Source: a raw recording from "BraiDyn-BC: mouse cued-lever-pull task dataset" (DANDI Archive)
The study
25 water-restricted, head-fixed mice were trained over 15 sessions to pull a lever with the right forelimb within 1 s of a tone and hold it for a water drop, during cortex-wide calcium imaging. The collection was made to relate cortical activity to movement and to behavioural change during learning.

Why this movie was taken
One of many recordings, not chosen for its content; training day 12, awake male VGluT1-Cre::Ai162 mouse VG1-GC#124, 117 days old. GCaMP6s in excitatory neurons reports population calcium, not single cells, through intact skull. Left panel: blue-excited fluorescence, fixed contrast. Right panel: blue minus violet dF/F against each pixel's 25th percentile in this clip, -5.9% (black) to +18.9% (white); some blood-flow signal may remain on vessels. Olfactory bulbs top, visual cortex bottom, left hemisphere left. 199 frames, 0 to 59.4 s, about 0.3 s each (9 raw frames averaged), so fast events blur. Scale not recorded. Tones (0.2 s): successful pull 18.2, 25.2, 37.3 s; too-short pull 9.4, 31.9, 52.4 s; missed 3.8, 43.9, 56.7 s. Water: 18.5, 25.9, 37.7 s. Longer pulls: 18.4-21.2, 25.8-28.4, 37.6-39.7 s; brief pulls and licks also occur at other times.

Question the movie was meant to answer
Where and when does dorsal cortical activity change, if at all, around tones, pulls, licks and water, and between them?

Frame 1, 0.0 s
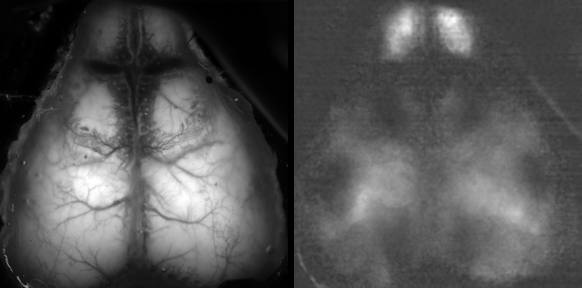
The excitatory neurons of this mouse's dorsal cortex carry GCaMP6s, so each region's brightness follows the summed calcium of many firing cells and their processes, smoothed by the sensor's slow decay. Through the skull we see the olfactory bulbs, then frontal motor cortex, the somatosensory areas behind and lateral to it, and visual cortex at the back. Callosal fibres link the hemispheres, while thalamic input and arousal-related neuromodulators adjust activity across them. From other work, a right forelimb pull should engage left motor and forelimb somatosensory cortex most, with licking and body movement adding broader, often bilateral activity. The trials will test whether tone, pull and water change this pattern on day 12.

No tone has sounded yet, but the cortex is not quiet. Both olfactory bulbs are the most active regions, probably driven by sniffing or breathing. An oblique band through posterior somatosensory and adjoining parietal cortex is raised in both hemispheres, running laterally and backward, while frontal motor cortex and medial visual cortex sit near their low reference level. This roughly mirrored pattern suggests shared spontaneous activity, or perhaps whisking or a postural movement; one frame cannot separate these, or show whether the activity is rising or fading.

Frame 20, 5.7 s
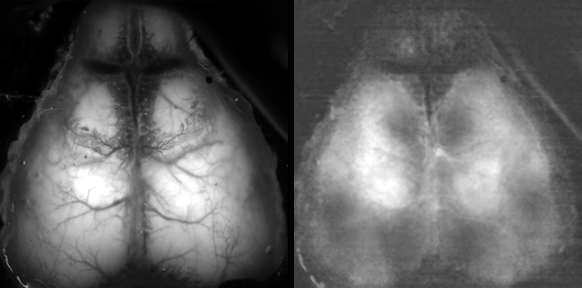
The cortex first fell quiet, then switched on broadly after the 3.8 s tone, in a trial scored as a miss because the lever was pulled too late. The posterior somatosensory-parietal activity faded within about 2 s, after a brief pull recorded at 0.2–0.8 s, so the opening pattern may belong to that movement. Right forelimb somatosensory cortex then dipped below reference for about 2 s. Both olfactory bulbs lost their signal too, perhaps because sniffing changed.

At 3.9 s most of the cortex was still low. Activity began to rise at 4.2 s, about when licking was recorded (4.4–5.3 s). By 4.8 s excitatory neurons in lateral frontal and somatosensory cortex of both hemispheres were active; two medial frontal patches rose with them but only about half as high, and medial posterior cortex rose least. By 5.7 s activity had strengthened, most in left sensorimotor cortex, opposite the right forelimb, which pulled the lever at 5.3–5.8 s. The left forelimb area already exceeded the right at 4.8 s, as preparation for that pull would predict. Licking, the late pull and arousal explain this spread and growth better than hearing the tone alone, though one trial cannot prove the tone started it. The bright midline vessels probably include residual blood-flow signal or slight brain movement.

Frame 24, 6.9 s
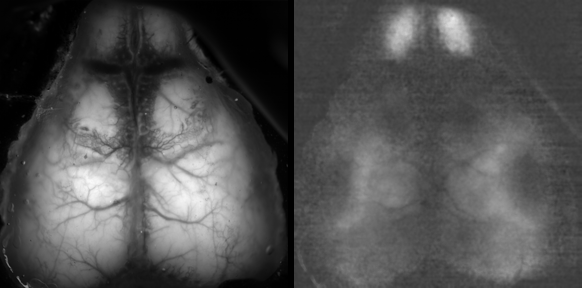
The sensorimotor episode is ending as the late pull stops (5.8 s), and the cortex is returning to a state like the opening one. Frontal motor cortex fades soonest, to about a third of its peak by 6.6 s and nearly to reference by 6.9 s, while somatosensory cortex declines more slowly. GCaMP6s itself decays over roughly a second, so excitatory firing probably fell sharply near 6.0 s, when the limb came to rest. The left bias also disappears: right forelimb somatosensory cortex holds its signal longer and is the stronger side by 6.6 s, so the late activity is not specific to the pulling limb. What remains at 6.9 s is a mirrored oblique somatosensory-parietal band.

Both olfactory bulbs switch on together from 6.3 s and rise through 6.9 s, probably through mitral and tufted cells driven by resumed sniffing. Bulbs and band were paired at 0.0 s too, which hints at a recurring behavioural state, possibly sniffing with whisking. The midline vessels lost their excess over the surrounding cortex within about 0.6 s, quick for blood flow, so movement may have contributed to it.

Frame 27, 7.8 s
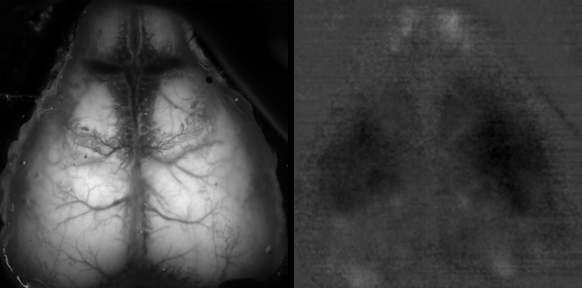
The cortex is now passing from the end of that episode into a trough, with no tone or water to explain it. Activity is lost in a rough front-to-back order: anterior somatosensory cortex fades by 7.2 s while the posterior-lateral end of the band persists, and by 7.5 s the clearest remnant is in right visual cortex. By 7.8 s only faint patches remain at the back of both hemispheres. This could be a wave of withdrawing excitation, or simply regions falling silent at different times.

Lateral sensorimotor cortex then sinks below reference on both sides, most deeply on the right. Excitatory neurons there are probably firing less than usual, through local inhibition or reduced drive, but undercorrected blood absorption after the 5.7 s activity could deepen the dip. A similar right-sided dip followed the opening episode.

The olfactory bulbs stay strong until 7.2 s, then fade, slightly after the band. That offset loosens the pairing proposed earlier: the two may share a behavioural state, but not one tightly locked drive.

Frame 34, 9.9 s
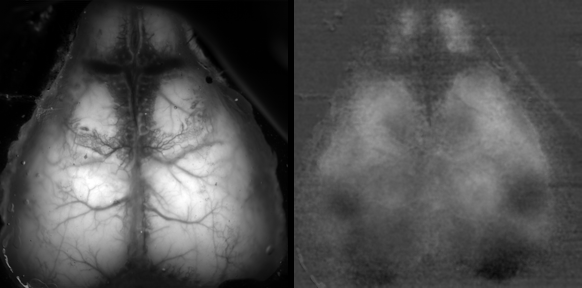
The 9.4 s tone, in a trial that will end in a too-short pull, interrupts a deep trough with a rapid, bilateral switch-on of frontal and sensorimotor cortex. Somatosensory cortex stayed below reference on both sides through 9.3 s. Excitatory neurons in frontal and forelimb somatosensory cortex are up by 9.6 s, and by 9.9 s lateral frontal and anterior somatosensory cortex lead, while two medial frontal patches rise in step but only about half as far. The same layout followed the 3.8 s tone, which strengthens a trial-linked explanation. The lever is not pulled until 10.2 s, and licking is recorded from 9.7 s, so the rise begins before the pull: a response to the tone, or preparation to lick and pull, is likelier than feedback from the moving limb. Neither side dominates on the left as a purely right-forelimb command would predict, so licking, posture or arousal probably contributes.

Posterior-lateral patches, probably whisker cortex, and visual cortex remain low. Visual cortex was already sinking before the tone, so the tone did not start that dip.

The olfactory bulbs fell at 8.1–8.4 s, then recovered from 9.0 s, before the tone and while somatosensory cortex was still depressed. This further weakens their proposed pairing and suits an independent sniffing drive.

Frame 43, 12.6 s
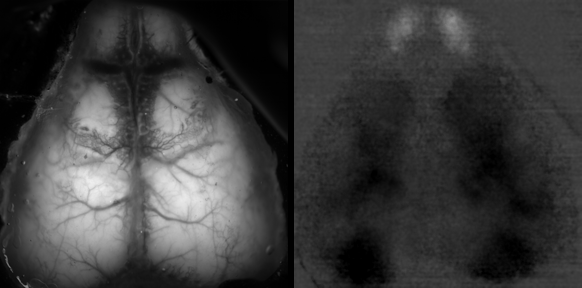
The tone-linked episode peaks during two brief pulls (10.2 and 10.6–10.9 s) and then collapses into another trough, in a trial that earned no water. Excitatory activity grows across both hemispheres to about 10.8 s, strongest in right lateral sensorimotor cortex around the forelimb area, while the medial frontal patches stay at about half the height of their neighbours and probable whisker cortex stays low. That right bias is on the wrong side for a purely right-forelimb command and reverses the 5.7 s bias, so left-limb, face or postural movement may contribute. Frontal activity has fallen by nearly half at 11.4 s, somatosensory cortex more slowly, as in the earlier episode.

By 12.6 s sensorimotor and visual cortex are below reference on both sides. This repeated rebound suggests reduced drive or inhibition after movement, though uncorrected blood absorption could deepen it.

The olfactory bulbs behave oppositely: they fall by 10.8 s, return by 11.4 s and are strong at 12.0 s. They were also low from 3.9 to 6.0 s, so sniffing may change during movement. The midline vessel signal again flashes and is mostly gone within 0.6 s, and the whole brain shifts very slightly with it, favouring brain movement over slow blood flow.

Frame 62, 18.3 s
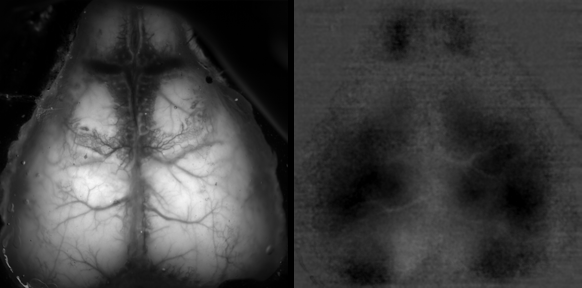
Medial frontal cortex leads a switch-on between trials, and the cortex then settles into a trough before the next tone. Sensorimotor suppression is deepest near 13.2 s. Excitatory neurons in the two medial frontal patches start to rise at 13.8 s, while somatosensory cortex is still deeply suppressed, and are the most active part of cortex at 14.1 s, around a brief pull (14.2 s) made with no tone or water. Lateral frontal and anterior somatosensory cortex join on both sides by 14.4 s. This differs from the tone-linked episodes, in which the patches reach only half the height of their neighbours. A medial premotor lead suits a self-started movement: in mice, secondary motor cortex is more strongly engaged, judged by its connectivity, when locomotion is self-started than when a treadmill imposes it (PMC10120783).

By 15.6 s somatosensory cortex is below reference again, while the patches persist and posterior cortex, more on the right, is active. The patches fade by 16.5 s, and medial posterior cortex is slightly raised from 17.4 s.

At 18.3 s the tone has only just sounded and sensorimotor cortex is still depressed, so no tone response is visible before the successful pull. The bulbs peak near 15.6 s and are lowest near 17.4 s; being low with cortex at 13.5 s, they are not simply its opposite.

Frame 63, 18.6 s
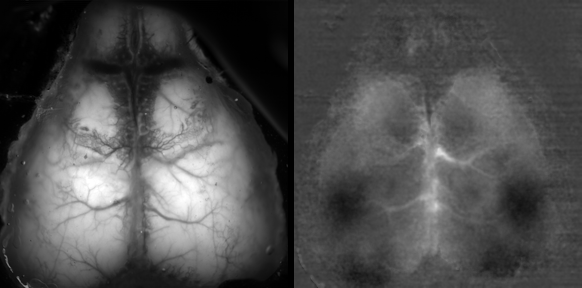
The first successful pull switches frontal and anterior somatosensory cortex on within one frame, straight out of the trough. Excitatory neurons there go from below reference to clearly raised on both sides, strongest in lateral frontal cortex. The tone (18.2 s), pull and lick onset (18.4 s) and water (18.5 s) are too close together to say which drives this. Preparing and executing the pull probably contributes, with licking or arousal recruiting both hemispheres; no clear left bias marks the right forelimb command.

The medial frontal patches rise in the same frame but only to just above reference, unlike their lead before the self-started pull at 14.2 s, and probable whisker cortex and lateral visual cortex remain suppressed. The same layout accompanied the unrewarded trials at 4.8 and 9.9 s, so its onset is not specific to reward.

The olfactory bulbs rise from their trough to about reference, perhaps as breathing or sniffing changes. The midline vessels and their branches brighten too abruptly for blood flow alone, again suggesting brain movement.

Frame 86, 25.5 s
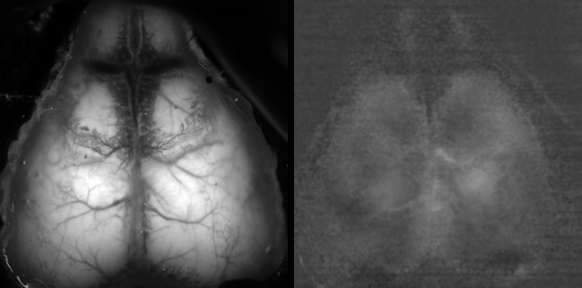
The long rewarded pull shifts the strongest excitatory activity from frontal cortex to two mirrored foci in medial posterior somatosensory cortex, probably hindlimb or trunk territory. The foci are clear by 19.8 s and stronger at 21.0 s, spreading anterolaterally while the lever is still held (to 21.2 s). Their symmetry suggests postural bracing and sensory feedback more than a right-forelimb command, although licking overlaps (to 20.8 s).

After release, frontal cortex fades first, leaving the oblique band at 22.2 s. By 23.1 s frontal and forelimb somatosensory cortex are below reference, again deepest on the right, so reward does not prevent the post-movement trough; the hindlimb/trunk foci stay just above reference. The bulbs, quiet during the hold, are strong from 21.9 to 23.1 s and off by 24.3 s, supporting altered sniffing around movement.

Visual and posterior-lateral cortex are deeply low at 24.3 s, before the 25.2 s tone, and a slight rise at 24.9 s subsides. At 25.5 s, after the tone but before the listed long pull (25.8 s), frontal and somatosensory cortex are modestly raised bilaterally, as licking begins (25.6 s). Tone-evoked arousal or preparation to lick and pull could explain this.

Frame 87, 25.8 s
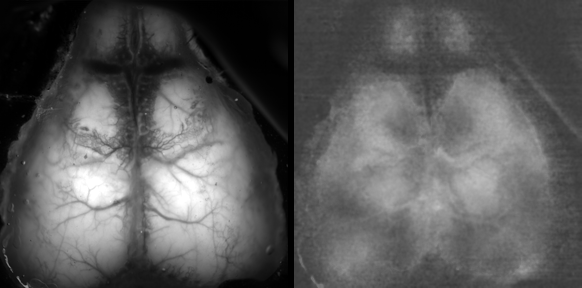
The second successful pull comes with a rapid, bilateral rise across most of the cortex, building on activity already present before it. Excitatory neurons in lateral frontal and anterior somatosensory cortex rise together within one frame, while the medial frontal patches rise with them but only about half as far. No clear left bias marks the right forelimb command. This frame may include pull onset (25.8 s) and water (25.9 s), and licking has just begun (25.6 s), so reward cannot be separated from movement.

Unlike at 18.6 s, the mirrored medial posterior somatosensory foci join at the start, and the right one was already raised at 25.5 s. If they are hindlimb or trunk territory, the mouse may be bracing before it pulls, so they are not only feedback from the hold, as I emphasised earlier. Posterior visual cortex also recovers from its trough, mostly in patches, while a lateral posterior strip stays low.

Both olfactory bulbs, quiet at 25.5 s, switch on again together, probably through renewed sniffing; this shows that bulb activity can accompany pull onset.

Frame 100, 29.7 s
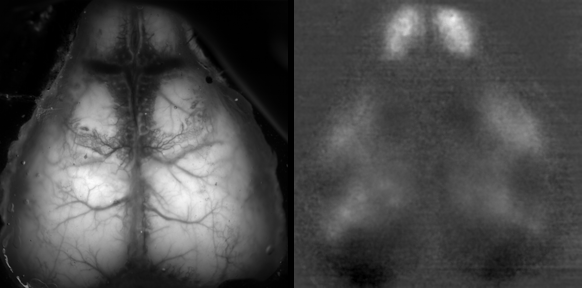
The second rewarded pull peaks early and then narrows: broad frontal and sensorimotor activity is strongest at 26.1–26.4 s and already falling by 27.6 s, although the lever is held until 28.4 s. Licking continues to 28.0 s, so neither holding nor licking needs excitation as widespread as starting the pull, where arousal may add. From 26.7 to 27.3 s the strongest focus lies in right lateral somatosensory cortex, at about the forelimb area and so on the wrong side for right-forelimb feedback; left-limb or postural movement is more likely. The mirrored medial posterior foci persist through the hold and to 29.1 s, consistent with bracing.

By 29.7 s those foci have nearly faded, leaving posterior-lateral remnants and lateral anterior patches, stronger on the right, perhaps orofacial cortex; no licking is recorded by then, so chewing, whisking or another face movement is a better guess. Visual cortex drops below reference on both sides, as it did before the tone.

The olfactory bulbs switch off at 26.4 s but begin recovering by 27.6 s, before release, and are very active by 29.1 s. Their return therefore does not require the hold to end, as the first rewarded trial had suggested.

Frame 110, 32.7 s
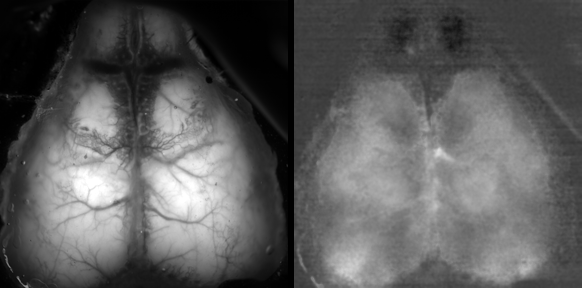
The cortex settles after the second rewarded pull, then switches on broadly with the 31.9 s tone and too-short pull. By 30.6 s sensorimotor activity is near reference, without the trough seen after the first rewarded pull, so that suppression is not an obligatory sequel to a long pull. Before the tone, at 31.2–31.8 s, excitatory neurons form discrete somatosensory foci, two on the left and a strong lateral one on the right, probably from whisking or a postural adjustment.

At 32.1 s, just before the pull (32.3 s), the rise is modest and diffuse; by 32.7 s lateral frontal and somatosensory cortex are raised on both sides. The medial frontal patches start no later than their neighbours but end up lower. Visual cortex, suppressed at pull onset at 9.9 and 18.6 s, rebounds to become strongly active in both hemispheres, especially the left. Arousal or body movement could drive this, as could visual input. Brain or head movement may add signal, since the midline vessels and an edge outside the cortex brighten too.

The olfactory bulbs fall below reference before the tone, by 31.2 s, and are only partly recovering by 32.7 s, so the pull did not start their decline.

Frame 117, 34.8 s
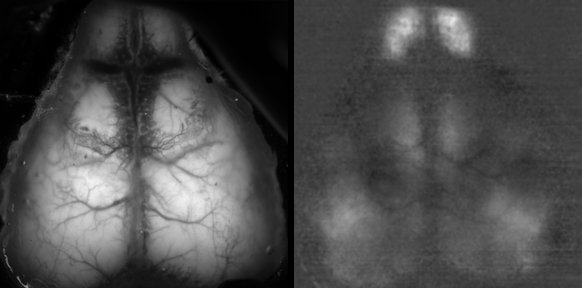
The unrewarded pull episode peaks near 33.0 s and, after the lever is released (33.3 s), breaks down in the familiar front-to-back order. By 33.6 s, excitatory activity is fading frontally but concentrated in an oblique right somatosensory band, ipsilateral to the pulling forelimb, so left-limb, face or postural movement again seems likely. Visual cortex stays active longer than frontal cortex and fades mostly after 34.2 s.

By 34.8 s, mirrored posterior-lateral foci remain, perhaps whisker or adjoining parietal cortex, while left medial somatosensory cortex dips slightly below reference. The medial frontal patches are the weak part of frontal cortex through 33.6 s, but they hold nearly the same level to 34.8 s as their surroundings fall, so they end as its most active part. Medial premotor circuits therefore outlast this pull, as they outlasted the one at 14.2 s, perhaps helping to stop or reset action.

The bulbs stay suppressed through 33.3 s, reach reference at 33.6 s and are strongly active by 34.2 s, probably as sniffing resumes.

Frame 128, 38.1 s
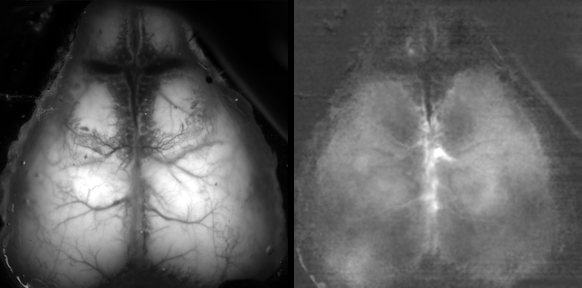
The cortex drops into another deep trough, recovers before the tone, then launches the third successful pull. By 35.4 s lateral sensorimotor cortex is far below reference on both sides, more extensively on the right, while the medial frontal patches sink to reference by 35.7 s and posterior cortex stays slightly raised until about 36.0 s. Most of this suppression lifts by 36.6 s. Recovery that quick suits excitatory neurons released from inhibition or regaining drive better than slow blood absorption, which I had kept open.

Small mirrored foci in medial posterior somatosensory cortex appear at 36.6 s, before the 37.3 s tone, so a spontaneous postural adjustment is more likely than tone-evoked bracing. At 37.5 s frontal cortex has risen only faintly. By 38.1 s, after pull onset (37.6 s) and water, both hemispheres are broadly active without a left bias. The medial frontal patches match lateral frontal cortex at first, at 37.8 s, then level off below it by 38.1 s. Left visual cortex also rises. The midline vessels and an edge outside the cortex flash, so movement probably adds signal.

The bulbs fall below reference by 36.6 s, before the tone.

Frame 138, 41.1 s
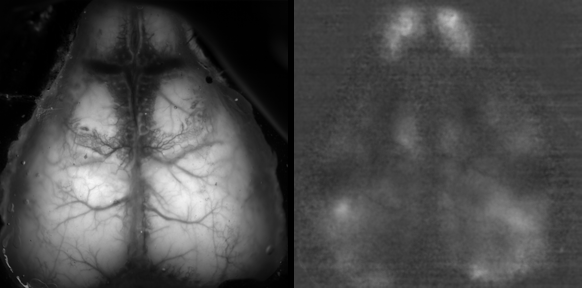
The third rewarded pull narrows broad activation into the mirrored medial posterior somatosensory foci, which stand out through the hold and outlast it. They are clear by 38.7 s and strong at 39.6 s, just before release (39.7 s). At 40.2–40.5 s, around a second, brief pull (40.2 s), activity broadens again and the foci extend backward and laterally along the parietal margin of whisker cortex, whose centre stays lower, making the oblique band. Bracing for the hold therefore cannot explain all of it; the repeated pull, a new postural adjustment or whisking is likely.

The olfactory bulbs, below reference until 39.3 s, recover by 39.6 s and are strong by 40.5 s. Their return near the band's expansion revives the idea of sniffing with whisking, though only loosely.

By 41.1 s most of the band has collapsed, fast for GCaMP6s, so excitatory firing probably fell abruptly. Posterior-lateral remnants persist on both sides. The medial frontal patches, low through 39.9 s, rise around the brief pull to peak near 40.8 s and still stand out at 41.1 s, more on the left, again outlasting their neighbours.

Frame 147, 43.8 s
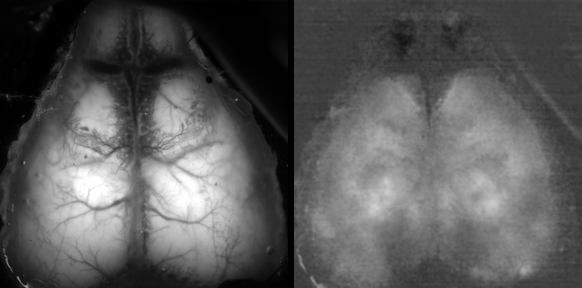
Sensorimotor cortex falls into a deep trough after the third rewarded pull, recovers, then switches on broadly around the tone of a trial that will be missed. At 41.4 s the medial frontal patches are still raised on both sides as lateral sensorimotor cortex sinks, again suggesting that medial premotor circuits outlast a movement. Suppression is deepest near 42.0 s, then shrinks to an oblique right somatosensory band and almost clears by 43.2 s, consistent with excitatory neurons regaining drive.

By 43.8 s frontal and somatosensory cortex are active bilaterally, strongest in the mirrored medial posterior foci, with medial visual cortex lagging. The medial frontal patches are as active as lateral frontal cortex, as around the self-started pull at 14.2 s. The rise was already under way at 43.5 s, before the tone (43.9 s), so the tone did not start it. No pull or lick is recorded and body movement from 42 to 44 s is well below average, so arousal, whisking or a small unrecorded movement is the likely cause, and that state may have competed with the pull. An edge outside the cortex brightens slightly, so movement may add signal.

The olfactory bulbs stay active through 42.0 s, drop below reference by 42.3 s and only partly recover, so their decline precedes this activation.

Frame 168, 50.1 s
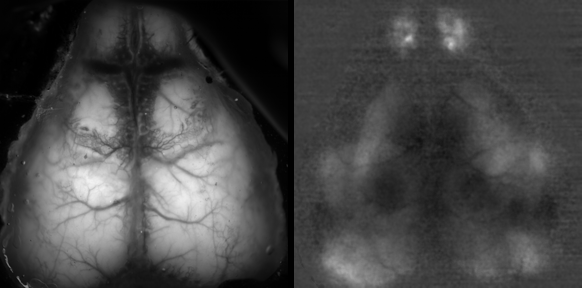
The missed trial brings one of the broadest and longest activations in the clip, so failing to pull in time does not reflect a quiet cortex. By 45.0 s excitatory neurons are strongly active across somatosensory and lateral visual cortex of both hemispheres; the right medial posterior focus outlasts its left partner. No lick or pull is recorded in this first bout and body movement is about average, so arousal or whisking is a likelier cause than a large movement; the tone may have added, but the rise had already begun. Activity eases by 46.8 s, then a second bout peaks at 47.1–47.4 s, strongest in left forelimb and whisker cortex, as the mouse licks (46.9–47.2 s). A brief pull at 48.5 s comes while activity is already falling.

By 49.2 s much of the activity has collapsed, with lateral visual cortex persisting. At 50.1 s the hindlimb/trunk foci and medial frontal cortex are below reference, while lateral bands, perhaps orofacial cortex, stay raised. Suppression therefore is not always lateral, and the medial frontal patches do not outlast every episode.

The olfactory bulbs switch on together, then the left falls steeply within 0.6 s and stays low from 46.8 to 48.9 s, apart from a partial return at 47.4 s, while the right stays strong until about 48.3 s. Shared sniffing rate cannot explain that. A human nasal cycle lasts hours (PMC5053491), so a sudden partial block of one nostril, a one-sided odour or side-specific bulb inhibition is likelier.

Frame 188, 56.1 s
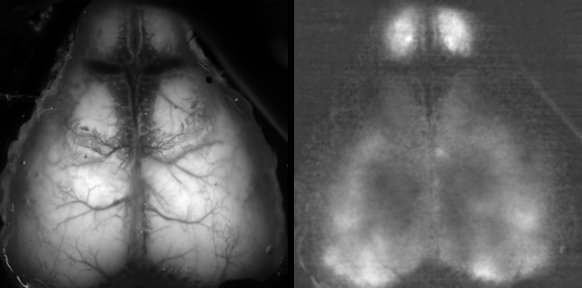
The last too-short pull comes with a modest response in two steps, and the first follows the tone rather than the pull. Beforehand, at 51.0 s, excitatory neurons in visual cortex are strongly active on both sides while the hindlimb/trunk foci are below reference; visual activity then fades before the 52.4 s tone, so these regions can be driven oppositely. At 52.5 s, before the pull and licking (both 53.0 s), frontal, somatosensory, posterior-lateral and visual cortex rise together on both sides, peaking at 52.8 s. Tone-evoked arousal or preparation fits this better than the limb movement itself. This first rise is mostly gone by 53.4 s. Lateral frontal and somatosensory bands then strengthen again at 54.0 s, during licking that earns no water (to 55.7 s), with a right bias that fits face, left-limb or postural movement better than a right-forelimb command. The hindlimb/trunk foci reach only slightly above reference, so bracing probably does not accompany every pull.

Activity then shifts backward: probable whisker cortex leads at 55.2 s, and visual cortex joins strongly from 55.5 s as frontal cortex fades, before the next tone.

The right bulb falls to about reference at 52.2–52.5 s, with its front part below, while the left stays slightly higher; this reversal of the earlier asymmetry is only about 2%. Both are strong from 55.2 s, probably with sniffing, perhaps alongside whisking.

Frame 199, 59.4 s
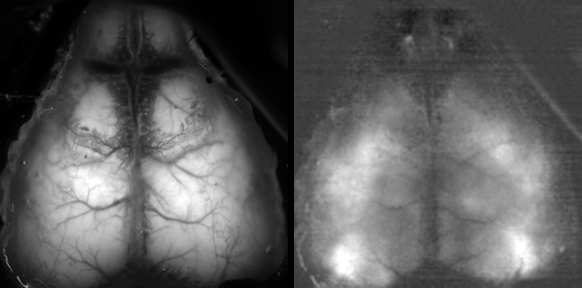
The last tone (56.7 s) is followed by a strong activation in another miss, but the strongest activity is posterior rather than frontal. Excitatory neurons in probable whisker and lateral visual cortex, already raised before the tone, intensify by 57.3 s as the mouse licks without pulling (56.9–57.4 s), and the right posterior-lateral side is dominant at 57.6 s; frontal cortex rises only modestly. Licking, whisking or arousal may be amplifying an existing state, with a possible contribution from nearby auditory cortex. The three misses thus share no single layout.

Frontal and somatosensory activity has mostly collapsed by 58.2 s, and lateral frontal cortex sinks below reference on both sides by 58.5 s while lateral visual cortex stays active. By 59.4 s lateral frontal-somatosensory bands switch on again and the mirrored lateral visual foci strengthen, nearly 3 s after the tone and around another lick (59.2 s), so a new movement or arousal bout is likelier than a tone response.

The olfactory bulbs nearly shut off at 57.3 s, partly recover by 57.6 s, then fall to about reference or just below at 59.4 s. Both losses accompany cortical activation, again suggesting altered sniffing during movement.

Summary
Excitatory cortical neurons, driven by thalamic, callosal and neuromodulatory input, switched repeatedly between broad bilateral activation and suppression, within about a second. GCaMP6s reports their summed calcium. Frontal and somatosensory cortex rose together around the too-short pull after the 9.4 s tone and the rewarded pulls (18.6, 25.8, 38.1 s), and also in misses (5.7, 45.0 s). Medial frontal patches rose at the same time but usually only about half as high; around a self-started pull they led (14.1 s). During rewarded holds, activity narrowed to mirrored medial posterior somatosensory foci, probably hindlimb or trunk cortex engaged by bracing (21.0, 39.6 s). Frontal cortex usually faded first, and sensorimotor cortex then often fell below reference (12.6, 23.1, 35.4, 42.0 s), perhaps through inhibition or withdrawn drive; the second rewarded pull was not followed by such a trough. Later episodes varied: the 52.4 s tone brought a modest, brief rise before the pull, and visual and probable whisker cortex led at 56.1–57.6 s. The olfactory bulbs followed their own course, probably reflecting breathing or sniffing.

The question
Partly answered. Dorsal cortex clearly changes around rewarded pulls: frontal and anterior somatosensory cortex rise bilaterally (18.6, 25.8, 38.1 s), then activity shifts to medial posterior somatosensory cortex during the hold (21.0, 39.6 s). Similar or larger activations occur in misses (5.7, 45.0 s), so success is not required, and right-forelimb pulls show no consistent left bias. Between trials, activity rose around brief pulls or licks (14.1, 47.1 s). In rewarded trials tone, pull, licks and water fall within about 0.3–0.7 s and cannot be separated. In the 9.4 and 52.4 s trials, however, cortex rose 0.5–0.6 s before the recorded pull, so hearing the tone or preparing to move can activate it before the limb moves the lever. One rise (43.5 s) began before its tone, with no pull or lick recorded. Three successes on one day cannot show learning.

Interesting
1. The two olfactory bulbs separated: the left fell steeply within 0.6 s and stayed mostly low at 46.8–48.9 s while the right was strong until about 48.3 s. The same mouse's left bulb dropped out for about 2 s in a resting session too. I am confident of the asymmetry, not its cause. It is too fast for a nasal cycle if mice resemble humans, in whom it takes hours (PMC5053491); a briefly blocked nostril or side-specific inhibition is possible. Record airflow in each nostril, then block one.

2. Medial frontal patches usually joined activations at about half the height of their neighbours, but led at 14.1 s around a self-started pull, matched lateral frontal cortex at 43.8 s before a tone, and outlasted it at 34.8 and 41.1 s. They may be premotor circuits that start or reset action without a cue. Confidence is low to moderate, because only one self-started pull showed a clear lead and 50.1 s was low. Align full-rate data to cued and uncued pulls and silence the patches.

3. Lateral visual cortex and the hindlimb/trunk foci were driven oppositely at 51.0 s, and visual foci were strong again at 59.4 s while medial somatosensory cortex was only modestly raised. Competing arousal or movement states are possible, with low confidence. Relate pupil, whisker and body video to activity, in darkness too, with vascular controls.

